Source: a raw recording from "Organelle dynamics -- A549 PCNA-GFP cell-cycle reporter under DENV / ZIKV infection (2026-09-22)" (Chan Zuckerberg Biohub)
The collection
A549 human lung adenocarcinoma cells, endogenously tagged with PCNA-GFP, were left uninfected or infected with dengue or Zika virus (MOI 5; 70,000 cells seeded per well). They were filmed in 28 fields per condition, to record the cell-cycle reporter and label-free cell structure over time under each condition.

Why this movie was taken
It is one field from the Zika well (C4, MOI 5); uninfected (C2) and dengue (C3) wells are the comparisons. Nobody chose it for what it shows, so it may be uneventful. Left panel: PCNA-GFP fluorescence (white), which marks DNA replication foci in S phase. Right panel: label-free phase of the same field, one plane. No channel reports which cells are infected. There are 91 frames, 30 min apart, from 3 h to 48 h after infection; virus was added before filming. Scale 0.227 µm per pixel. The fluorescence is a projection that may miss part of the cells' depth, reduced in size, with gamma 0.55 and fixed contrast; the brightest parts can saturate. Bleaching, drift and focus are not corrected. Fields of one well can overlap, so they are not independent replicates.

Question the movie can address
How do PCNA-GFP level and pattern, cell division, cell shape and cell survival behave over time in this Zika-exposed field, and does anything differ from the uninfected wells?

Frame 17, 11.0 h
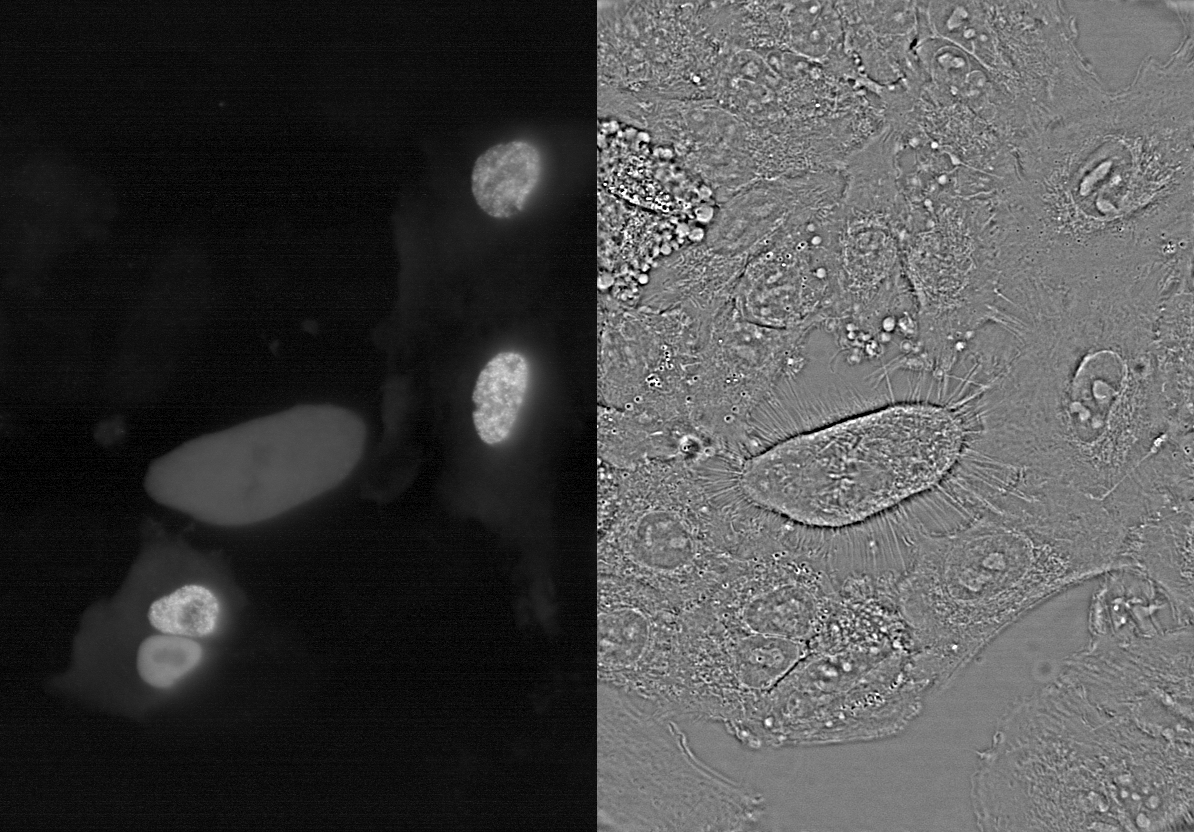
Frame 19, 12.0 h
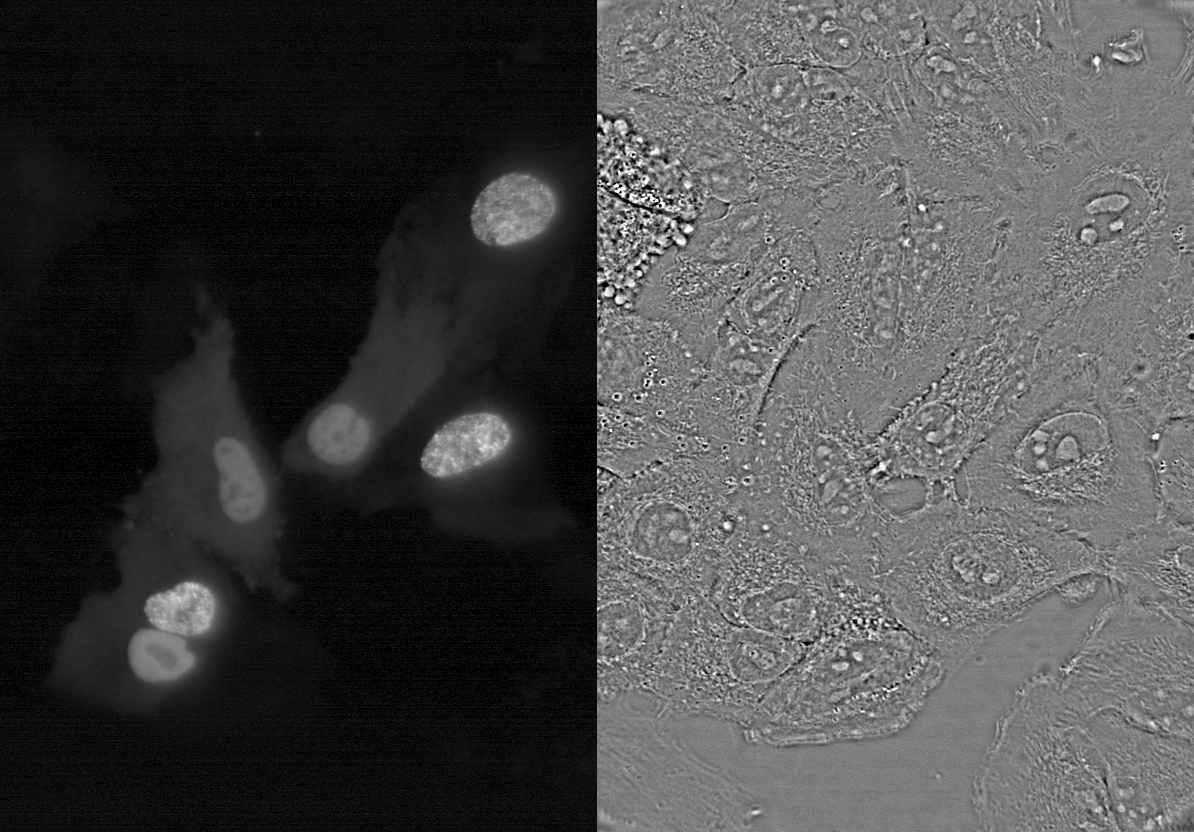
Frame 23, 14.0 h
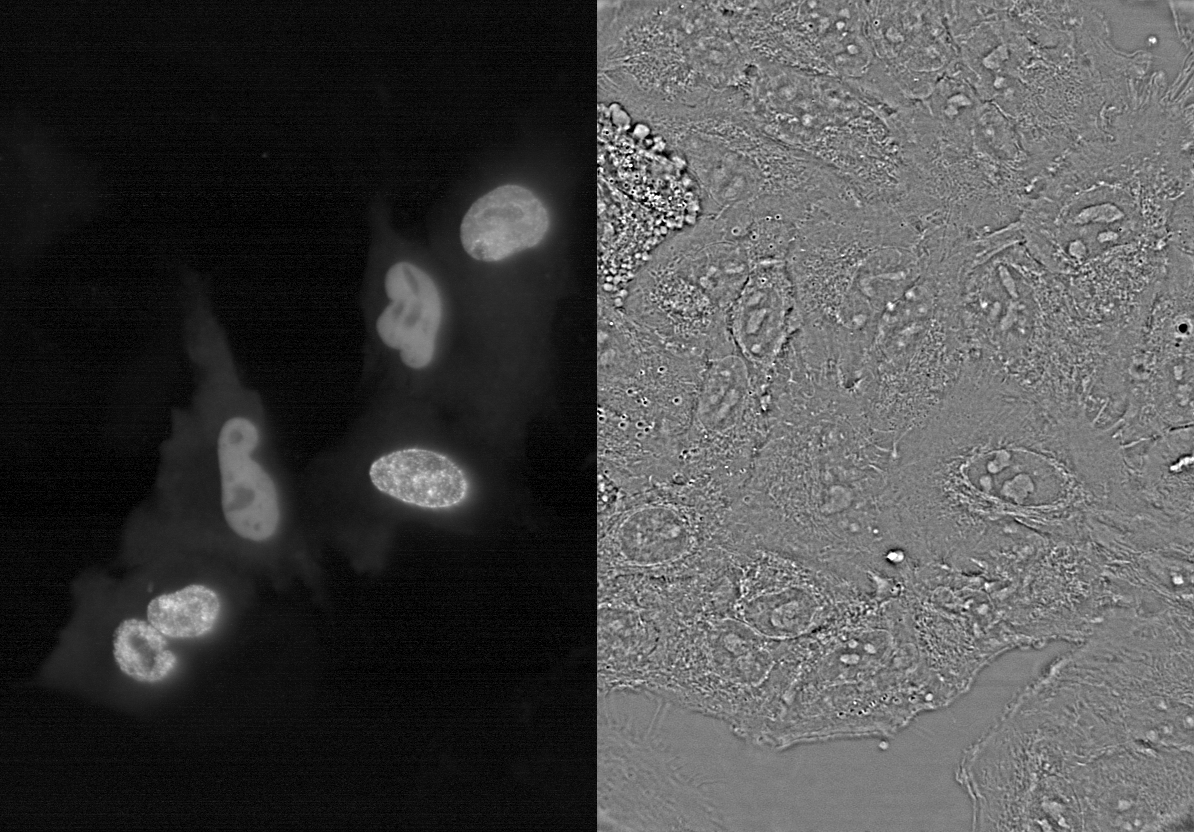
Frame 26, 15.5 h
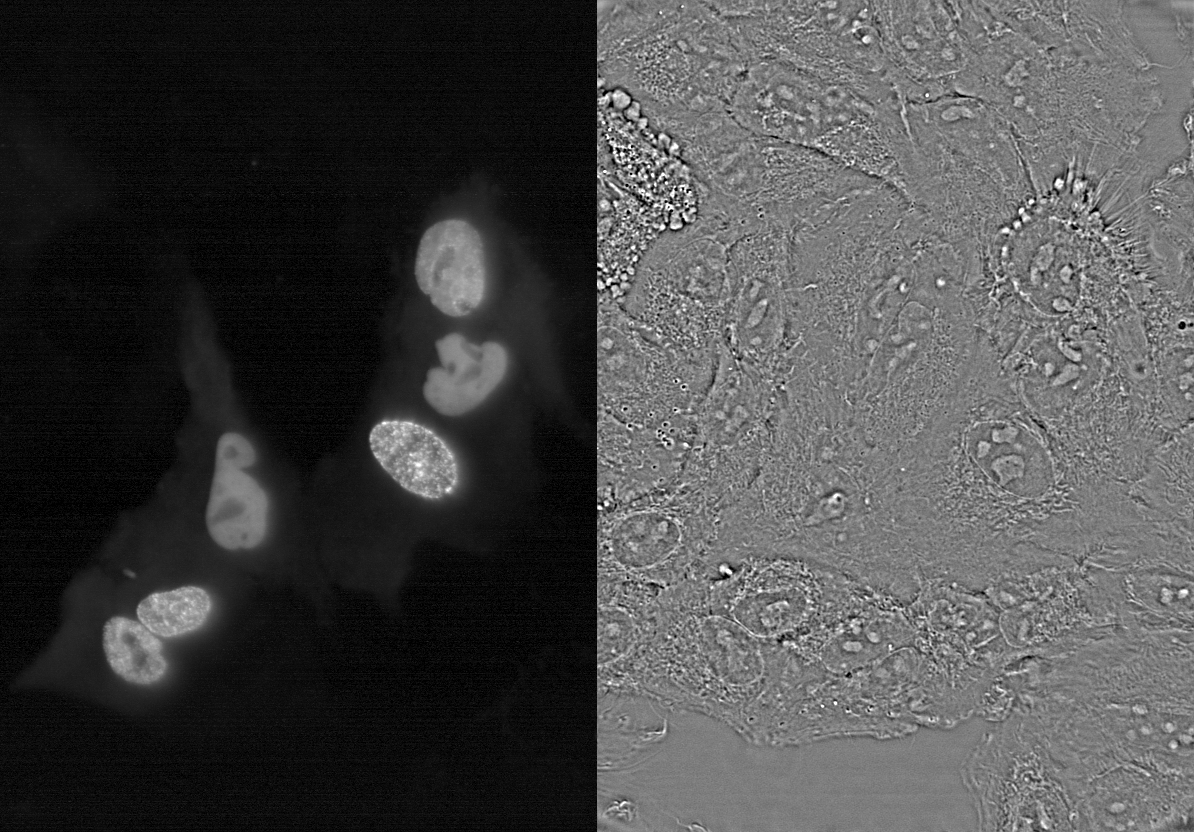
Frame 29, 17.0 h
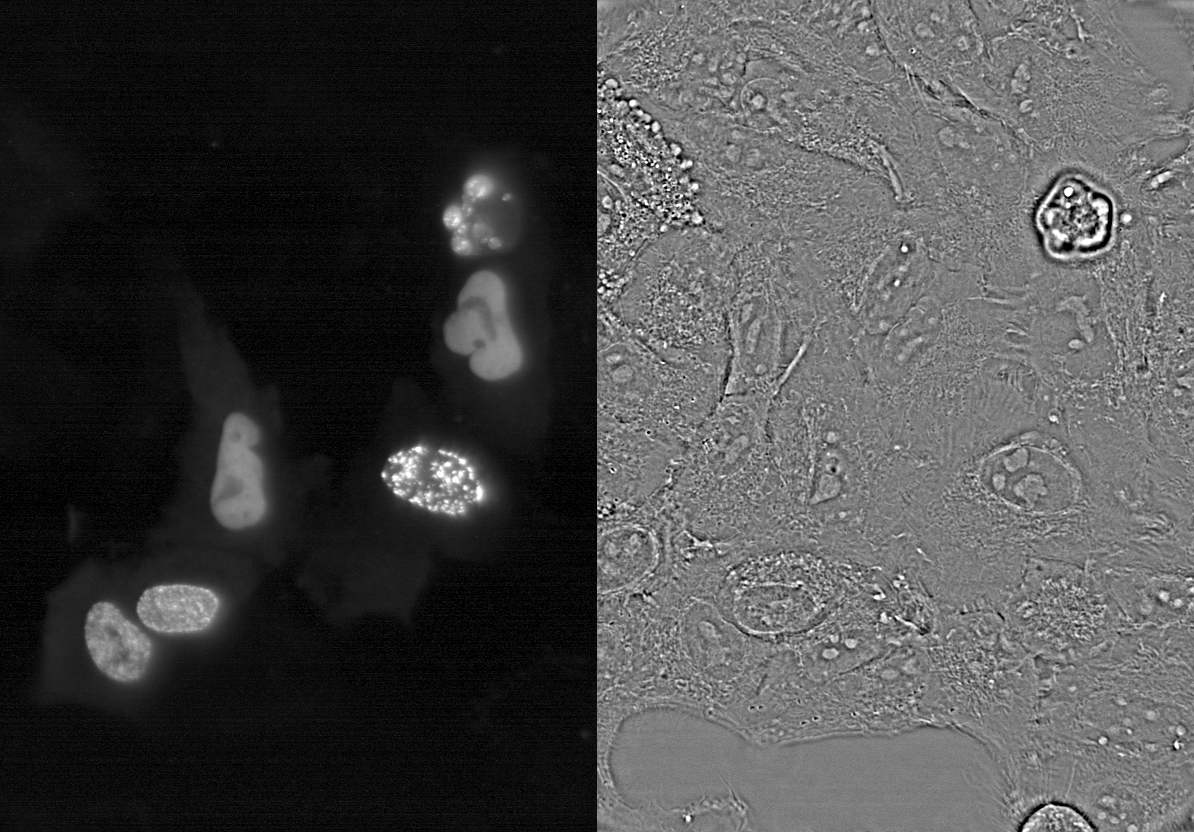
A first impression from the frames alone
One nucleus stays in an apparent S phase for about 24 h, with little pattern change near the end, then dies. Seen: PCNA foci appear at 8.5 h and persist at 32.5 h, and between about 24.5 and 31 h the pattern of many small foci changes little. The middle cell completed S phase in about 11 h, and its partner, starting 4 h later, finished in about 17.5 h. The notes give 15–16 h for some uninfected nuclei. Known: S phase normally moves from fine foci to rim foci to a few large late foci. Inference: forks may have slowed or stopped, or PCNA may have stayed on chromatin after synthesis. The apparent stall overlaps in time with the PCNA-poor zone, so nuclear squeezing, infection or depleted replication factors could contribute. It is one cell.

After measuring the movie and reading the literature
Unusually long S phases in Zika-exposed cells
One Zika-exposed cell showed DNA-replication spots for about 24 hours, against 12.5 to 16.5 hours in 12 uninfected nuclei, lost them without the usual late pattern and then died, but whether the virus caused this is untested and several neighbours replicated normally.

Untested first: no channel shows which cells are infected, and no marker of DNA synthesis or damage was filmed. What can be seen is how long PCNA foci last and how they look.

In twelve uninfected nuclei followed from start to end, foci lasted 12.5-16.5 h, and all twelve reached a strong contrast in the last 6 h before PCNA turned diffuse. A thirteenth, in a third field, was lost from view with foci after about 16 h.

The right nucleus of the pair kept foci in all 49 frames from 8.5 to 32.5 h, about 24.5 h, with no break. At 15 h of S, when ten of twelve controls had finished, it was still at mid-S contrast. It then weakened unevenly while the nucleus shrank. Foci were gone at 33.0 h and the cell was blebbing at 33.5 h. The observation is confirmed, except that the last hours are a slow fading and the foci go just before death. Its partner took 18 h but reached normal late clusters.

Across three Zika fields, 4 of 12 hand-picked nuclei exceeded the control maximum: this pair, and two in field 0191 (at least 20.5 h, and about 25 h in a nucleus cut by the frame edge). Those two were chosen partly because they looked long, and the pair may be sisters. Much speaks against a general effect. Five of 12 took a normal 11-16 h, one of them replicating from 19 to 35 h after infection. Three of the four long ones were slow but progressing, and two of these finished. Only 2 of 12, the right nucleus and one in 0139 whose foci faded after about 5 h, lost foci without a late pattern and then died. A pair in 0139 was still in S when filming ended, at a length within the control range.

A granular PCNA-poor zone and later a vacuole formed beside the right nucleus. Zika replication vesicles are reported to gather on one side of the nucleus in A549, so infection is plausible. Virus, stress, an inherited defect, squeezing and retained PCNA all remain possible.

The projection may miss depth, so fading foci in a shrinking, thickening nucleus could be partly optical; no depth stack was available. It cannot create 24 h of foci. Sampling adds about half an hour at each end.

The nearest paper I opened describes DNA damage and unscheduled mitosis in Zika-infected neural progenitors. What remains new is a live single-cell record of S-phase length, from one Zika and one control well. EdU with viral antigen and γH2AX is the deciding test.

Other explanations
1. Slow cell for reasons unrelated to virus (aneuploidy, prior damage): about 25%. For: the paired cells are both long (18, 24.5 h) and may be sisters, so they may count as one case; S began early. Against: two more long nuclei in 0191 and none in 12 controls.
2. Stress of a dying culture without infection of that cell: about 20%; overlaps with the favoured reading and cannot be separated without a viral marker.
3. Nuclear squeezing as the cause: about 10%, not exclusive. It could explain the fading (area down 28%) but S was already slow by 23 h, near its largest area.
4. PCNA kept on chromatin after synthesis ended: about 15%, not exclusive; untested without EdU.
5. Foci lost as part of dying, not replication failure: likely for the last 1-2 h (about 50%); does not explain the preceding length.
6. Ordinary S-phase completion at 33.0 h, death following by chance: about 15%. For: the last foci are at the rim. Against: no late clusters.
7. Two S phases: no frame without foci in 12-60, so not seen at 30 min sampling.
8. Projection or focus: cannot make the duration; could weaken foci in a shrinking, thickening nucleus (about 20% for the fading).
9. Entosis for the crescent vacuole: about 5%.

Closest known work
Nearest opened: PMC9093132 (Rychlowska 2022; passages). Zika-infected neural progenitors accumulate DNA damage without Chk1/Chk2 activation and enter unscheduled mitosis. Same: Zika disturbs genome maintenance and the cell cycle. Differs: neural progenitors; no PCNA time-lapse or S-phase length in the passages returned. Left as new: single-cell live S-phase length in a Zika-exposed A549 culture. It cites Hammack 2019 (J Virol 93, e00638-19), which I did not find or open; my memory that it reports S-phase arrest is only a lead and could make this finding ordinary.
PMC13288479 (Basu 2026; passages opened): one-sided replication-vesicle clusters in Zika-infected A549; fits the zone beside the nucleus; nothing on DNA replication in the passages returned.
Not opened, abstract or opening only: PMC10754076 (perinuclear flavivirus replication compartments); PMC9606669 (Zika and DNA-PKcs); PMC11765805 (hydroxyurea removes PCNA rapidly); PMC3447815 (live PCNA staging of S phase).

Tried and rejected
My first draft linked the defect to S phases running after about 22 h of infection; I withdrew it because one nucleus in 0139 replicated from 19 to 35 h and finished normally in 16 h, and the main example began at 8.5 h. I also withdrew 'fails to mature' as a general Zika feature, since only the right nucleus and the aborted one show it to the end; the pair in 0139 is censored, and in one of the two the index fluctuates (0.20-0.33) rather than falling steadily.
Whole-field segmentation failed, so I used guided tracking. Areas and integrated GFP jump where nuclei are cut or merged, also in controls, and integrated GFP fell in one uninfected edge nucleus (833 to about 450), so the GFP fall in the right nucleus is weak evidence.
Not done: blind or random choice of nuclei, dengue, the remaining Zika fields, phase comparison with uninfected cells, statistics. The middle main-field cell (about 11 h) comes from the supplied frames only. EdU, γH2AX and viral antigen cannot be tested here.

